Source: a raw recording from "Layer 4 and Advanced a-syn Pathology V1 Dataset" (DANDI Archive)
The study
Alpha-synuclein preformed fibrils, which seed Lewy-like aggregates, were injected into mouse primary visual cortex (V1), and neuronal calcium was later imaged there in living mice, in layer 4 (Scnn1a-Cre:GCaMP8s, 3-6 months after injection) and at an advanced stage (Thy1-jRGECO1a, 11-13 months).

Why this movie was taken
It is one of many runs collected to follow V1 activity, here a spontaneous run in Thy1-jRGECO1a mouse 1161, 11 months after injection. The file does not say whether this mouse got fibrils or was a control. Two-photon imaging of jRGECO1a, a red calcium indicator in excitatory neurons, brighter when they fire; it does not label aggregates. Left: fluorescence, fixed contrast. Right: same field, dF/F above each pixel's 30th percentile in this clip, black 0% to white +60%; fine speckle is noise, embossed edges are tissue motion. The clip is 59.6 s (raw frames 672-1271 of 3000, 10 Hz); 4 raw frames are averaged per movie frame (0.4 s), then rigidly aligned and smoothed in time and space, so brief or faint events may be blurred. Bleaching is not corrected. Scale not recorded; the picture may be rotated or mirrored.

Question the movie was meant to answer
Which structures in this field, if any, change in calcium signal during a spontaneous run, when, and are any changes shared or separate?

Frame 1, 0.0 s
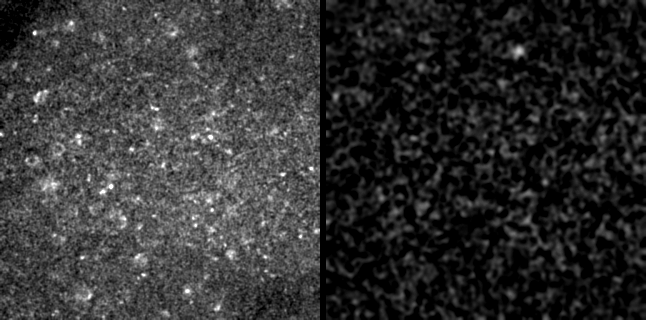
Excitatory neurons in the visual cortex of a living mouse are mostly quiet as the clip opens, with one clear exception. Each expresses jRGECO1a, which brightens when calcium enters through voltage-gated channels during spikes; buffering and pumps then clear the calcium, so in other cortical recordings a burst leaves a transient lasting from a few tenths of a second to seconds. A few cell bodies show as dim rings, as expected when the indicator fills cytoplasm but is largely excluded from the nucleus, and the haze between them is probably neuropil: dendrites and axons too fine to resolve. The many small bright specks barely register in dF/F, so they are not raised above their own baseline now; they may be indicator trapped in lysosomes, known for jRGECO1a, or age-related lipofuscin.

In dF/F, one compact spot in the upper field stands well above the speckle and coincides with a diffuse, soma-sized patch of fluorescence, so that neuron probably fired recently. Whether its calcium is rising or falling cannot be told yet. A fainter spot nearby is uncertain.

With no stimulus imposed, the run tests whether ongoing network activity recruits neurons singly or together. Aggregates are unlabelled and treatment is unknown, so this activity cannot be assigned to pathology.

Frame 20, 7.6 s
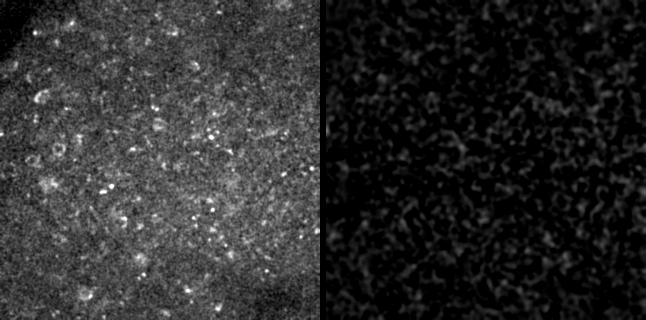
The neurons active early in the clip fire briefly and at different times, and the field is quiet again by 7.6 s. The upper cell's signal falls from about +40% to a trace by 1.2 s, so the opening frame probably caught the end of its transient, with calcium being pumped and buffered away once spiking stopped. It flickers weakly again near 6.0 s.

At 1.2 s a different soma-sized patch, beside a pair of persistent bright specks left of centre, stands out in both fluorescence and dF/F, with a fainter spot to its right. The patch peaks near 1.6 s at about +47%, and both are lost in the speckle by 2.8 s. Those two may have shared input, but one coincidence cannot show it. A diffuse patch near the centre rises at 3.2-3.6 s, and a compact body just below the upper cell at 4.4-4.8 s, each without a strong partner. Near 6.0 s a cell body in the lower field brightens weakly, close to noise.

The specks stay bright without flashing, consistent with a store of indicator or pigment rather than spiking. Ring-shaped somata look crisper without a matching dF/F rise, so focus or averaging is likelier than activity. No field-wide event recruits the population.

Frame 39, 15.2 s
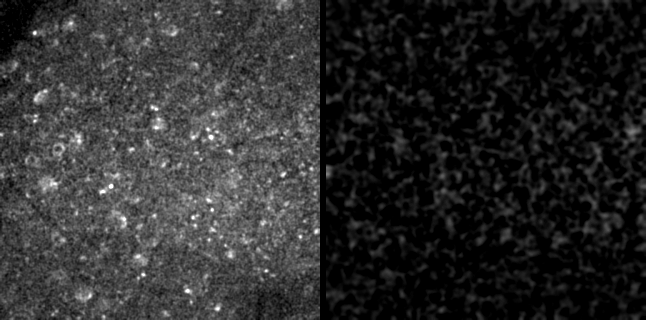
Single neurons, at most, become active in this stretch, each weakly and at a different time, and the population is near baseline again by 14.0 s. The clearest case is a cell body in the upper field that brightens at 12.8 s in both dF/F and fluorescence, then is lost by 14.0 s. That fits a few spikes admitting a small calcium load that is quickly buffered and pumped out.

A lower-field soma is faintly raised at 8.8 and 10.0 s, which makes it more credible than a single-frame flicker. Other weak spots, including one beside the bright speck pair at 8.8 s and one at the right edge at 15.2 s, are too close to the noise to call.

The whole field is slightly lifted around 10.0 s, then darkens. Weak shared neuropil input could do this, but so could a small shift in focus or brightness. No group of cell bodies clearly rises together, so sparse, separate firing remains the better reading.

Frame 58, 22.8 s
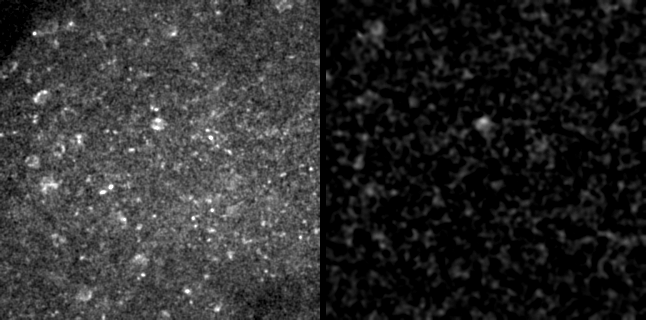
Excitatory neurons keep firing sparsely, but this stretch holds the first hint of overlap. The crescent-shaped soma near the upper left edge peaks at 16.8 s, nearly 40% above baseline, and is lost by 19.2 s, which fits a short burst whose calcium is then buffered and pumped out. At 17.6 s a compact body at lower right and a diffuse soma in the upper field also brighten, in fluorescence as well as dF/F. The compact body just below that diffuse soma, active earlier in the clip, then becomes the strongest signal, at about +44% by 18.4 s. It rises again weakly near 20.0 and 21.2 s and reaches baseline only by 22.0 s, so it probably fired several times rather than clearing one load slowly.

By 22.8 s a soma just below the upper pair of bright specks has risen clearly from baseline at 21.6 s, so its spikes are recent. An upper-left patch and a left-side ring cell are weakly raised too. Shared input could produce this, but a nearby ring changes shape in the same frame, so tissue motion may add to the weaker signals. Most somata do not join, so I still see no population-wide event.

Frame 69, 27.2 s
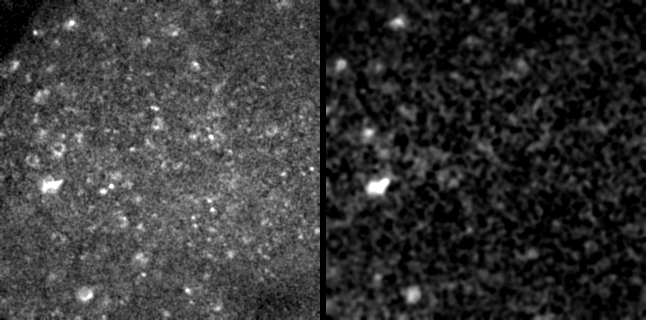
Several excitatory neurons are now active together, the strongest shared activity so far. First, the soma below the upper speck pair stays raised at 23.6 s, when a compact body above and to its right also brightens. Both fade by 24.4 s and the field is quiet at 24.8 s, fitting brief spiking followed by calcium clearance.

A lower-left soma then starts to rise at 25.6 s, is clear at 26.4 s and is still raised at 27.2 s, which suggests continued spiking or slow clearance. Within the last 0.8 s, an irregular cell body on the left jumps to the +60% ceiling, probably a strong burst, and three smaller bodies on the same side brighten with it. Common input could recruit them, but the lower-left cell led, and most somata do not join.

The haze lifts slightly too, perhaps neuropil activity. However, many specks dim and the crescent-shaped soma changes shape, so a focus shift or motion may add to the weaker rises; it is less likely to explain the largest one.

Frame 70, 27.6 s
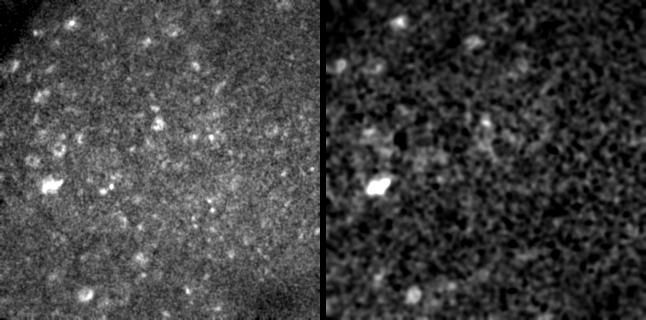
The shared episode now reaches the neuropil: the haze between cell bodies climbs from about 5% above baseline at 27.2 s to about 9% at 27.6 s, by similar amounts in every quarter of the field. In other mouse V1 recordings, neuropil calcium pools many axons and dendrites and rises coherently over at least 200 micrometres [PMC5519560], so network drive could do this. The bright specks lose more contrast in the same step, however, so the tissue is also moving or defocusing.

The neurons are at different phases. The irregular left cell stays at the dF/F ceiling and its bright area fills out slightly, so its calcium is still high. The lower-left soma and the upper-left body also stay raised, while the small body above the irregular cell dims slightly without returning to baseline.

Meanwhile a soma near the top of the field brightens, and so does the one below the upper speck pair that was active at 22.8-23.6 s, which may be firing again. Staggered recruitment would fit a common drive reaching cells with different thresholds. Most somata still do not join clearly, and motion may contribute to the weaker rises.

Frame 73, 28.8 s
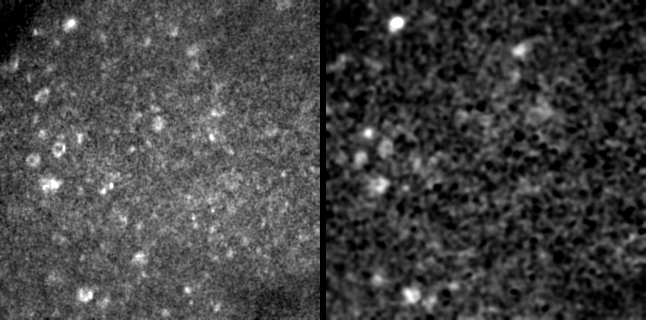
Activity passes between neurons while the surrounding neuropil stays about 10-11% above baseline. The irregular left cell stays at the dF/F ceiling through 28.0 s, then drops below it by 28.4 s, so its spiking has probably slowed. The upper-left body moves the opposite way, climbing to the ceiling by 28.4 s and staying there, which fits additional spikes adding calcium faster than it is removed. The soma below the upper speck pair peaks at 28.0 s and is only weakly above the raised haze by 28.8 s, a brief transient that supports renewed firing.

From 28.4 s, an upper-field body and a cluster of left-side cells, including two ring-shaped somata, rise together, while the lower-left soma stays raised. Shared drive with different response times could produce this staggering.

The bright specks are at their weakest at 28.0 s, with about two thirds of their usual contrast, so focus or position has shifted and weaker rises may be inflated. It cannot easily explain opposite changes in the two strongest cells.

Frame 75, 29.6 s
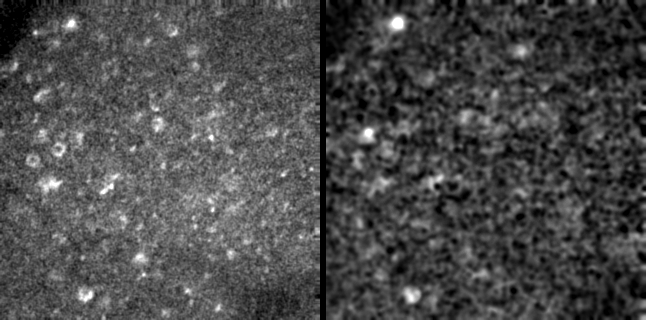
The shared episode is at its broadest rather than ending: the neuropil climbs to about 14% above baseline by 29.2 s and holds there, while individual neurons within it turn over. The specks are regaining contrast at the same time, so a growing defocus does not readily explain the rise, and activity in many axons and dendrites becomes the better reading.

The irregular left cell keeps falling, from clearly raised at 28.8 s to a faint, broken patch at 29.6 s. The indicator's half-decay is about 0.1-0.2 s in several Thy1-jRGECO1a lines [PMC6181368] and about 0.4 s after viral expression [PMC4846379]. A fall of roughly 1.5 s to half is slower than either, so its spiking probably tapered off rather than stopping at once. The two ring-shaped somata and the upper-field body also weaken, while the lower-left soma remains raised.

The upper-left body holds near the ceiling, and the small body above the ring cells peaks at 29.2 s and stays high, so both probably keep firing. Beside the left speck pair, the soma active at 1.2-1.6 s brightens again. The specks smear into a streak with dark spots alongside, so displacement distorts its outline.

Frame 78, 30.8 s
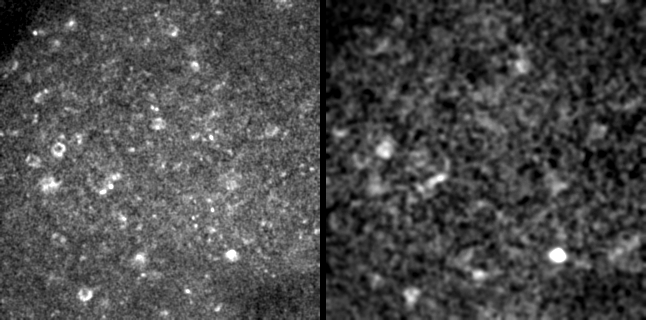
Activity hands over again inside a field that is still broadly raised. The neuropil stays about 13-14% above baseline through 30.8 s although the specks have regained more than nine tenths of their usual contrast, so most of this lift now looks like real axonal and dendritic calcium rather than defocus.

The small body above the ring cells fades sharply by 30.0 s, and the upper-left body drops from near the ceiling to a weak trace by 30.4-30.8 s, as expected once spiking falls off. The lower-left soma stays raised, so its calcium has been high for about 5 s, more likely from repeated spiking than from one slow decay.

A compact lower-right body starts to rise at 29.6-30.0 s and is at the dF/F ceiling by 30.4 s, brightening in fluorescence too. This fast rise suggests a burst that begins while the others are fading. The soma beside the left speck pair also peaks at 30.4 s, about 60% above baseline. It lies where the same cell brightened at 1.6 s, so firing is likely, though the smeared specks show some motion.

A ring cell and a small upper-field body rise, and the irregular cell briefly rebounds at 30.0-30.4 s, perhaps with renewed spikes.

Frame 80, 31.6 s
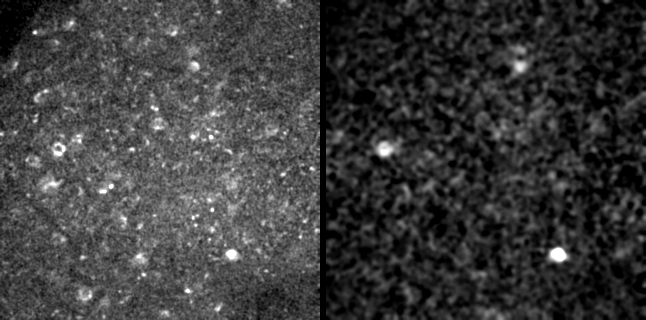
The broad episode now subsides, and strong activity narrows to three sites. The neuropil falls from about 14% above baseline at 30.8 s to about 7% at 31.6 s. The specks are near full contrast throughout, so fewer active inputs are a likelier cause than a focus change.

The compact lower-right body stays at the dF/F ceiling, and its fluorescence is level at about 65% above baseline, so continued spiking is roughly matching calcium removal. The ring cell on the left climbs by 31.2 s and is still high at 31.6 s, and an upper-field body stays raised, with a fainter soma just above it.

The lower-left soma weakens from 31.2 s and is nearly lost by 31.6 s, ending about 6 s of raised signal, probably because spiking stopped and its calcium is being cleared. The soma beside the left speck pair fades over the same 0.8 s, as the streak there and a band at the right edge vanish; clearance and tissue settling probably both contribute.

The ring cell persists in sharp focus, which favours real firing. The remaining cells overlap, but their onsets differ, so shared drive remains unproven.

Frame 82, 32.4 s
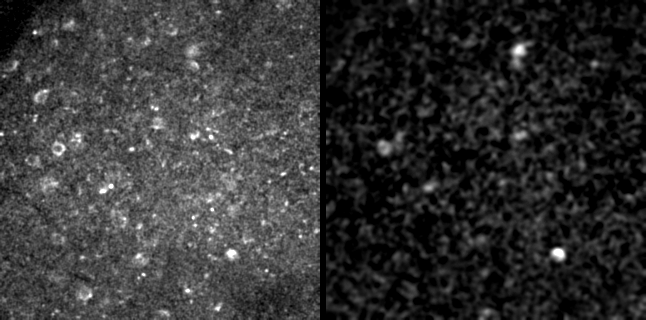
Two adjacent upper-field neurons trade places: the lower body, active since about 30.4 s, fades from 31.6 to 32.4 s, while the diffuse soma just above it rises to the stronger of the two. Both are level at 32.0 s, so their transients overlap but are separate, as expected if one stops spiking while its neighbour speeds up. The crescent-shaped soma opens out by 32.4 s, so some local tilt is possible, but the specks keep full contrast. Because each of the pair has also brightened without the other earlier in the clip, separate firing is the better reading.

The left ring cell weakens steadily, and its dF/F now forms a ring, matching indicator kept out of the nucleus; its calcium is probably being cleared after firing. The compact lower-right body has begun to decline, from about 66% to 52% above baseline, although clipping still shows it near the ceiling.

Small rises at the left speck pair may reflect motion, and a weak one beside the upper-right specks could be either motion or a few spikes. The neuropil keeps falling, and no new group is recruited.

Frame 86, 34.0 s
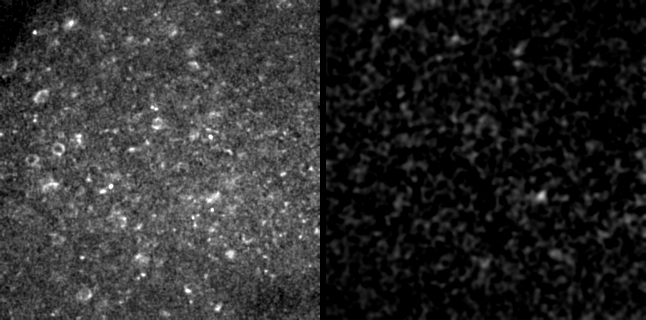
The group active since about 30 s is now falling quiet, while two other cell bodies begin to rise. The compact lower-right body declines smoothly, from about 52% above baseline at 32.4 s to 18% at 34.0 s, having been near 67% at 31.2 s. Losing half its signal over almost 2 s is slow for jRGECO1a, whose half-decay in V1 is 0.4 s or less [PMC4846379; PMC6181368], so its spiking probably tapers off rather than stopping abruptly. The ring cell approaches the noise by 33.6 s, and the neuropil is back at baseline.

The upper-field pair exchanges again: the diffuse soma weakens from 33.2 s as the body below it brightens a second time, peaking near 33.6 s, and both are faint by 34.0 s. The specks keep steady contrast throughout, so renewed spiking in the lower cell is likelier than focus alternating between two depths.

An elongated body right of centre emerges by 33.6 s and strengthens by 34.0 s, when a body near the upper left edge also rises; both brighten in fluorescence too and are probably newly firing. The overlap alone cannot show shared input.

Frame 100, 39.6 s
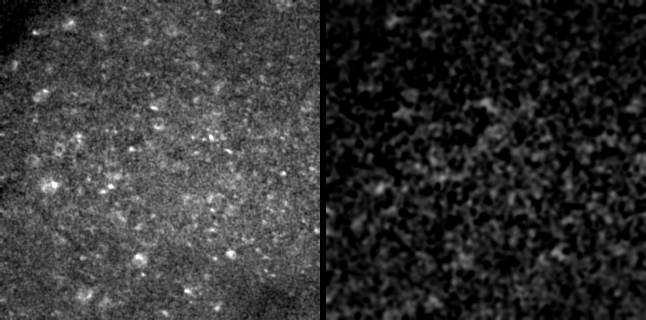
The neuron right of centre leads a short run of firing, and the population then falls quiet. Its soma nears the dF/F ceiling at 34.8 s, drops by about a third by 35.6 s, holds there until 36.4 s and is only a trace after 36.8 s. The pause in the decline suggests a burst followed by a few later spikes rather than one passive clearance. A faint extension to one side at its peak may be a process or nearby neuropil.

It is not quite alone. The upper-left-edge body peaks at 34.4 s and fades by 36.0 s, and a body near the right edge reaches about +40% at 34.8-35.2 s before it too is lost by 36.0 s. These three overlap but peak at slightly different times, and the neuropil stays near baseline, so nothing field-wide accompanies them. An upper-field body flickers weakly at 38.8 s.

At 39.6 s the haze lifts about 4% and the irregular left cell brightens modestly. Shared neuropil input could begin this way, but the specks have lost over a quarter of their contrast since 38.4 s and rings lose definition together, so tissue motion or defocus contributes.

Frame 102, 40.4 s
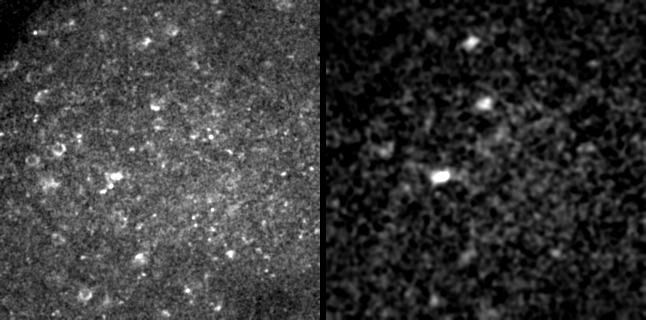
Three well-separated excitatory neurons switch on almost together, one of the tightest coincidences in the run, and the neuropil rises with them. The soma just above the left speck pair, probably the cell active at 1.2-1.6 s and near 30.4 s, reaches the dF/F ceiling by 40.0 s, and its bright area fills out by 40.4 s, as expected if a burst admits calcium faster than pumps and buffers remove it. A body near the top of the field also appears at 40.0 s and strengthens. A third, just above the upper speck pair, grows from a faint trace at 39.6 s.

The haze stands about 6% above baseline at both 40.0 and 40.4 s, even though the specks regain full contrast by 40.4 s, so this lift is probably real neuropil activity. That makes common input more plausible, but 0.4 s frames cannot order the onsets, and most somata do not join clearly.

The irregular left cell's modest rise is gone by 40.4 s, so it was not the start of a burst. A left ring cell rises weakly as focus returns; refocusing may inflate that signal and the one above the upper specks, where the soma below stays dark, but hardly the strongest cell.

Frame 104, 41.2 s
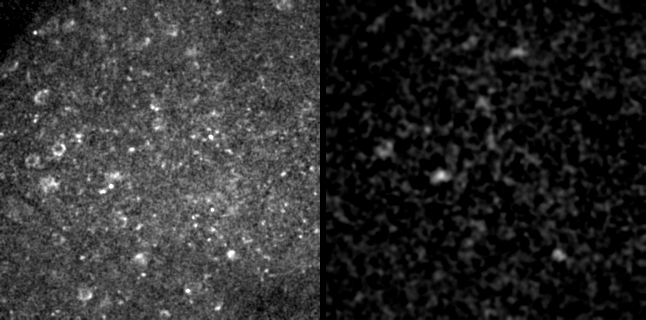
The three neurons that switched on together now clear calcium together, and the neuropil falls with them, which strengthens the case for a brief shared input, unlike the staggered episode after 25 s. The body near the top and the one above the upper specks both weaken by 40.8 s and are only traces by 41.2 s. The soma above the left speck pair is still at the dF/F ceiling at 40.8 s, over a smaller area, and clearly lower by 41.2 s. Its longer signal probably reflects a larger calcium load from more spikes, rather than slower pumps. The haze drops from about 6% above baseline to about 1% over the same 0.8 s with the specks in steady focus, so a focus shift is unlikely to be creating these declines. One coincidence still cannot prove common drive.

Against that fall, a compact lower-right body stays raised and brightens slightly, and the left ring cell stays weakly raised, so both are probably firing on their own schedule. A diffuse upper-field soma emerges by 41.2 s, in fluorescence too, and remains tentative.

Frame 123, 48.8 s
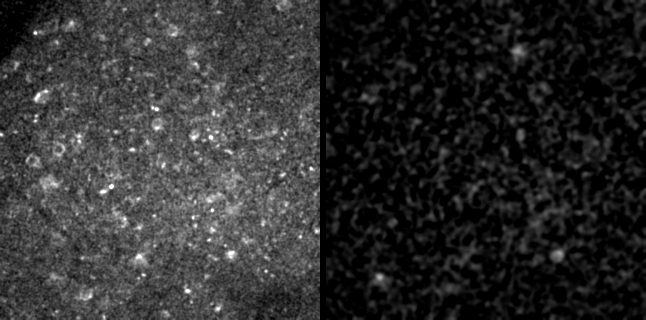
One lower-right neuron dominates this stretch, while others fire around it at different times. Its compact body is only modestly raised at 41.2 and 42.4 s, then sits at the dF/F ceiling near 43.6 s. Beneath the clipping, its fluorescence declines slowly from about 66% to 50% above baseline by 46.0 s, then falls to about 28% by 47.6 s. So slow a decline, far slower than the indicator's own, points to repeated spiking at a gradually falling rate.

The upper-field soma I called tentative at 41.2 s is confirmed: it peaks at 42.0 s at about +63%, is still weakly raised at 43.6 s and is gone by 44.8 s. A compact body beside the upper-right group of specks rises from 45.2 s, stays high at 45.6-46.4 s and fades by 47.6 s. It lies well away from the member of the 40 s trio above the upper speck pair, so it is a separate cell or process. The three peaks are offset, so these neurons show no shared onset.

By 48.8 s a lower-left body brightens and the upper-field soma is weakly raised again, perhaps new firing. Most somata stay at baseline.

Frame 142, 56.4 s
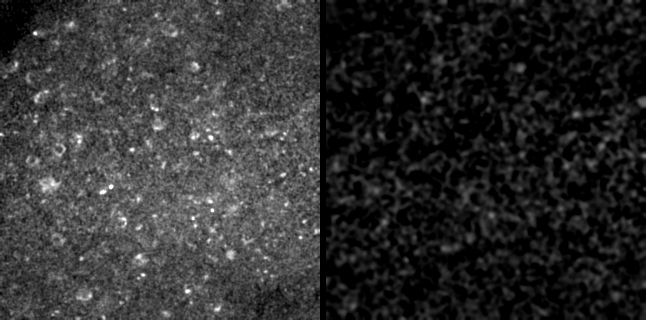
The compact lower-right neuron fires again, and the population then settles near baseline. Its soma had not returned to baseline since the last bout. It climbs from about 28% above baseline at 48.0 s to nearly 40% at 49.6 s, stays around 30-35% until 52.0 s and is lost by 52.8 s as its fluorescence dims too. A signal that climbs rather than decays means fresh spikes were adding calcium, so this is a new bout rather than the tail of the last one. The same cell also rose near 17.6 s and strongly at 30-33 s, so its repeated firing probably reflects its own excitability or a recurring input.

It is briefly accompanied. The crescent-shaped soma reaches about +33% at 49.2 s and is near baseline by 50.4 s, and the neuron right of centre brightens weakly at 49.2-50.0 s. The lower-left body and the upper-field soma raised at 48.8 s are both gone by 50.0 s. The irregular left cell rises weakly at 52.8 s and fades by 55.2 s, and the lower-left soma flickers near 53.6 s, perhaps a few spikes each.

By 56.4 s the haze lifts slightly, and faint spots at the lower body of the upper-field pair and the right edge remain tentative.

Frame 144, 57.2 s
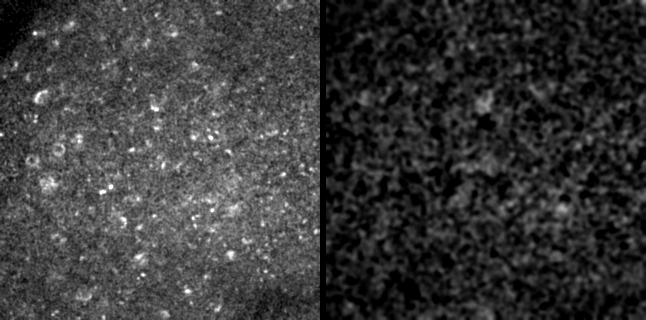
A diffuse rise spreads through the neuropil, from about 2% above baseline at 56.4 s to about 7% at 57.2 s, by similar amounts in every quarter of the field. The bright specks keep their contrast throughout, so low-level shared input to fine dendrites and axons is now a likelier cause than defocus, although small local displacements remain possible. No cell body fires strongly with it.

The most conspicuous local rise, just above the upper speck pair, lies where one of the 40 s trio brightened, so that neuron may be firing a few spikes. A dark patch deepens directly beneath it, where the soma below the pair dims, so a local tilt or depth change could instead favour one cell over the other. A body further right, which also brightened weakly near 9.6 and 18.4 s and is not the cell active near 34.8 s, rises modestly in fluorescence as well, so a few spikes are possible. The crescent-shaped soma begins to brighten.

The faint upper-field spot of 56.4 s does not grow as the haze rises, which argues against sustained firing there.

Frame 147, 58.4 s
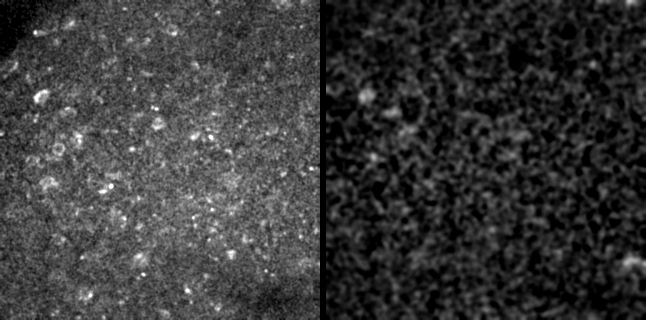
The crescent-shaped soma near the upper left edge probably fires a brief burst while the neuropil is still raised. It climbs from about +20% at 57.2 s to a strong signal at 57.6 s, peaks near +39% at 58.0 s and is already weaker at 58.4 s, consistent with spikes admitting calcium that is then buffered and pumped out. Its fluorescence thickens and its hollow fills, as they did when it rose near 16.8 and 49.2 s, and its compact dF/F patch has no matching dark flank. The specks stay in focus, so a field-wide depth shift is an unlikely cause, though local tilt could add to it.

A smaller body beside it emerges at 58.0 s and strengthens as the crescent fades, so any shared input did not give them the same time course. A body at the lower-right edge also brightens by 58.4 s, but its position leaves it tentative.

The rise above the upper speck pair and the dark patch beneath it vanish by 58.4 s, as the soma below reappears, which fits either a brief transient above or local displacement. The diffuse neuropil lift peaks at 57.6 s, about 8% above baseline, and has eased only to about 6% by 58.4 s.

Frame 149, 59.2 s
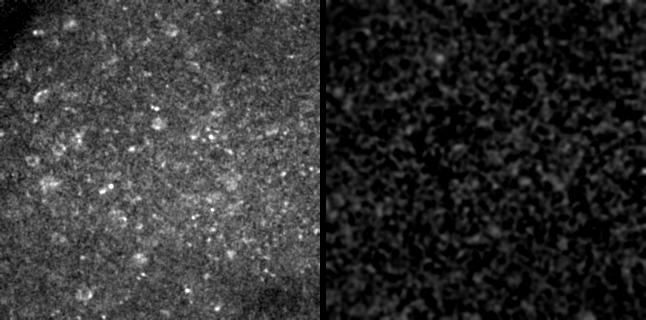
The last weak signals end and the population closes the clip near baseline, with no new strong recruitment. The crescent-shaped soma falls from about +32% at 58.4 s to a trace by 59.2 s, and the smaller body beside it is lost too. A fall within 0.8 s matches the soma's own decline after 17.2 s and is no faster than jRGECO1a allows, since its half-decay in V1 is 0.4 s or less [PMC4846379; PMC6181368]. A brief burst therefore remains the simplest reading, though local tilt may contribute because the crescent thins in fluorescence as it fades.

At 58.8 s a small body beside the left ring cells rises and is fading by 59.2 s, perhaps after a few spikes, while the irregular left cell dims slightly below baseline. The soma below the upper speck pair shows a bright arc over a dark patch, which fits displacement, although a weak transient could add to it. The lower-right-edge signal persists as an arc to 58.8 s, then vanishes.

The neuropil falls from about 6% to under 3% above baseline while the specks hold steady, so the shared lift is ending rather than simply losing focus. A faint upper-field spot is tentative.

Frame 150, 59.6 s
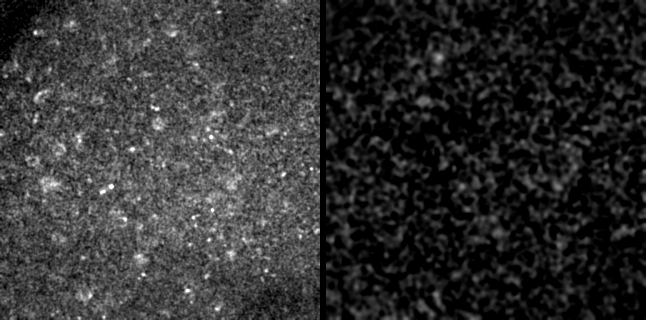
The population ends the clip near baseline, with no neuron clearly firing and no shared event now. The faint upper-field spot from 59.2 s persists and strengthens slightly, so a small calcium rise after a few spikes is possible. However, fluorescence there shows only a dim, diffuse patch, and temporal smoothing can carry one fluctuation across neighbouring frames. A second weak spot below it appears only now and is too close to the noise to call. A left ring cell regains definition without a matching dF/F rise, so refocusing or noise is likelier than spiking.

Over the minute, individual excitatory neurons changed mostly at separate times, and a few did so repeatedly: the lower-right cell, both members of the upper-field pair and the soma above the left speck pair. The group after 25 s overlapped but was staggered, and only the trio near 40 s rose and fell closely together. The neuropil, in contrast, lifted across the whole field near 27-32, 40 and 57-59 s. Sparse somatic firing riding on occasional broad input would fit this, but one minute cannot establish that input, and nothing here links the activity to synuclein pathology.

